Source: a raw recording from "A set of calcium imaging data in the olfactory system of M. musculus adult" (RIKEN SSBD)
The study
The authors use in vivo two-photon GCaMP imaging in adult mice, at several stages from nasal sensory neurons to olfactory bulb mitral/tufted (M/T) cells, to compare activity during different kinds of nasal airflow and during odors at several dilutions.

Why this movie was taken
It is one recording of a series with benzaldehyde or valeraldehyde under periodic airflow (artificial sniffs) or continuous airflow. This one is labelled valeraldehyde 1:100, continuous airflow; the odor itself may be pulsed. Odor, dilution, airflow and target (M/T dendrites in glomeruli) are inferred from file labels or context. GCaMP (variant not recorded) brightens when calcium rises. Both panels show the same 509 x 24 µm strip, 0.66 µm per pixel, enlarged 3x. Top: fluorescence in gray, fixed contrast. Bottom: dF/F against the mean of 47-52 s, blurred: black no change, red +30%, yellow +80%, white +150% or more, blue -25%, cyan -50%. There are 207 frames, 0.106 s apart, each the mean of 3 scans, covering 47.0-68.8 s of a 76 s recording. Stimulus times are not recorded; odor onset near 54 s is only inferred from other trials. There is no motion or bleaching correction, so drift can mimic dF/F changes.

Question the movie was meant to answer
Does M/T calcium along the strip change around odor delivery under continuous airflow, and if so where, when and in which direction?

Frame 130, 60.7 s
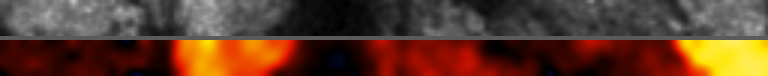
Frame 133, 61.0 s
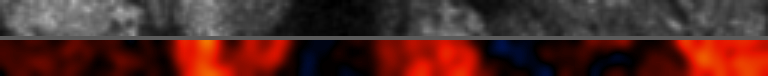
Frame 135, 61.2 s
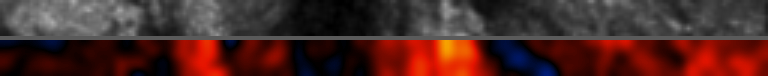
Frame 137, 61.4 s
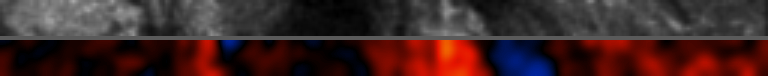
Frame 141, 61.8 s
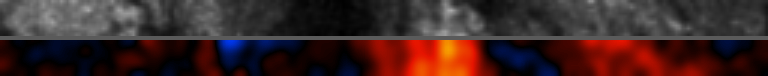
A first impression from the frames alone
One odor-excited glomerulus pauses at odor end, then re-activates and holds its calcium for more than 7 s while the other main responders go silent. Seen: after the last pulse the patch falls to about 10-20%, below all earlier troughs. It then climbs from 61.0 s, while the first responder and far end are still falling, and remains about 35% raised at 68.8 s. During the odor the same patch lost about half its signal between 0.59 s pulses, so slow clearance or slow GCaMP decay cannot explain the plateau; calcium must keep entering. Earlier notes report the same lull and rise in a repeat valeraldehyde trial but not in benzaldehyde trials, which weakens a focus-shift explanation. Inference: this could be persistent or rebound firing inside the bulb. It could equally be a high-affinity glomerulus still answering a low residual concentration desorbing from mucus or tubing, with the lull as a brief inhibition or the end of the strong input. The two predict different causes of odor 'memory' and this movie cannot separate them.

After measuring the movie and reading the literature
One glomerulus pauses, then stays active after odor
In both of two valeraldehyde trials from one imaged strip, an odor-excited spot in the mouse olfactory bulb dips for about half a second after the last odor pulse and then stays raised for at least six seconds, whereas in two benzaldehyde trials under the same airflow it only dips.

What could not be tested comes first: there is no blank-air trial, odor sensor, sensory-terminal imaging or second animal, so the cause of the plateau is unknown.

The observation itself holds in 2 of 2 valeraldehyde trials under continuous airflow. The patch follows each odor pulse, then after the last pulse falls to 7-8% on the map scale, far below the main movie's lowest earlier trough of 41%, and within about 0.3-0.5 s of that low is back near its plateau of 31-32% (gray values). The plateau lasts to the end of the excerpt, declining slightly in both trials. In the repeat the odor train began 0.54 s later, and the lull moved with it. Lateral drift, clipping and left-region brightness do not account for it. Averaging three scans blurs timing by about 0.1 s but cannot make the event.

In benzaldehyde/continuous trials the same patch dips and only returns to baseline (2 of 2), while the first responder stays raised. After-maps under continuous airflow agree within an odor (0.99) and oppose each other across odors (-0.66 to -0.75, 4 of 4 pairs). I infer that the dip, seen in 6 of 6 trials, and the later plateau are separate processes.

Several results limit this. Within benzaldehyde, changing the airflow changes the after-map (correlation 0.35-0.46), and under periodic airflow the patch is raised after benzaldehyde too (2 of 2). Odor is confounded with recording block, with dimmer baselines in the valeraldehyde files. In benzaldehyde/continuous trials the left region brightens by 11% and drifts up to 1 px, so some of the first responder's rise could be axial movement. The first reader's claim that other responders go silent is also too strong: neighbouring areas stay raised and the first responder climbs back.

On mechanism, in 2 of 2 periodic benzaldehyde trials the patch's sniff-locked amplitude nearly doubles after odor and its phase moves to the odor phase. This favors drive gated in the nose, such as residual odor, though in a different odor and airflow from the finding. Against a simple residue, the valeraldehyde plateau hardly fades and the strongest valeraldehyde responder ends below baseline. I give residual odor about 0.5, bulb persistence about 0.3, and state, block or airflow-gain changes about 0.15.

Nearest known work that I opened is PMC13066794, which reports long, odor-specific afterimages in mouse M/T glomeruli with mostly inverted ON and OFF patterns. What remains is a small addition: an excited glomerulus that dips and becomes active again. The source paper was not available; the record does not mention it.

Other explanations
1. Residual odor on sensory neurons (about 0.5 as main cause of the plateau).
For: odor-phase-locked after-response in 2 of 2 benzaldehyde/periodic trials; no clear pulse rhythm in the valeraldehyde plateau under steady flow; a slight decline in both valeraldehyde trials, about 2 standard errors each.
Against: the decline is very slow; the periodic-benzaldehyde patch and the continuous-benzaldehyde G1 grow; the strongest valeraldehyde responder ends below baseline; the patch half-rises about 50 ms after G1 in both valeraldehyde trials, so nothing marks it as most sensitive (limited by 0.106 s sampling); benzaldehyde residue would have to leave the patch flat under one airflow and raised under the other.

2. Persistent or rebound activity inside the bulb (about 0.3).
For: dip then rise; some glomeruli below baseline while others are above; odor and post-odor values weakly anticorrelated for valeraldehyde (-0.22, -0.20); published OFF states with odor offset checked by a photoionization detector.
Against: positive odor-post correlation for benzaldehyde (0.49-0.55 continuous, 0.88-0.89 periodic); the sniff-phase result.

3. Change of brain state, recording block or airflow gain (about 0.15).
For: odor confounded with file order and baseline brightness; after-maps depend on airflow; sniff modulation falls in some regions (x 490-550 from about 24 to 3-6%) while rising in the patch.
Against: locked to odor end, including the 0.54 s shift in Val21.

4. Drift, focus change or bleaching as main cause of the valeraldehyde patch plateau (about 0.05 or less). Against it: checks. Axial movement is not directly measurable here.

5. Slow GCaMP decay (below 0.02). Excluded by the dip.

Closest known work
Nearest opened: PMC13066794 (mice and locusts, iScience 2026). Same: M/T glomerular dendrites under two-photon GCaMP; odor-specific activity long after offset ("inverted odor afterimage"); offset verified by photoionization detector; release from inhibition proposed. Differs: it stresses nearly exclusive, anticorrelated ON and OFF ensembles; here one strongly excited glomerulus dips and becomes active again, and benzaldehyde trials show positive odor-post correlation. What is left as new is only the dip-then-plateau in one excited glomerulus (2 of 2 trials) and the dependence of the after-map on airflow; I read passages, not the whole paper.

Patterson, Lagier and Carleton 2013, PMC3761593 (attempted, not in the open collection; known from title and citing text): odor afterimage in the mouse bulb.

PMC5960692 (opened): fly odor-specific post-stimulus calcium including receptor axons; different species.

PMC13116878 (opened): basal glomerular activity depends on airflow and odor environment; not about offsets.

PMC4585128 (opened): reduced glomerular-layer responses for minutes after 30 s of odor; opposite sign.

PMC8275716 (opened): M/T calcium signals last longer than spikes, a caution against reading the plateau as firing.

PMC3578271 (listing only): odor offset coding in juxtaglomerular neurons.

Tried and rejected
- Lateral drift as cause of the patch plateau: subpixel shifts, negligible simulated effect.
- Left-region brightness change: subtracting it keeps the contrast.
- Clipping: none in the patch during valeraldehyde; 0.1-0.8% during benzaldehyde odor; none after odor.
- Slow indicator decay: rejected by the dip.
- Fixed clock or duplicate recording: the lull follows the 0.54 s later odor train in Val21.
- Continued odor pulses: no clear 1.66 Hz component in the valeraldehyde plateau (1-3% against a null of 1.5-2.6%).
- Earliest onset as a sign of lowest threshold: not supported.
- My first draft called the plateau trendless and the left region odor-insensitive; a check corrects both. The slope script that failed in a check was rerun there.
- Excerpting and averaging: each frame is a mean of 3 scans, which blurs timing to about 0.1 s but cannot create a dip of several frames or a plateau. The file stops at 68.8 s of 76 s, so the end of the plateau is unseen. Missing offset subtraction in the colour map scales dF/F down, not its time course.

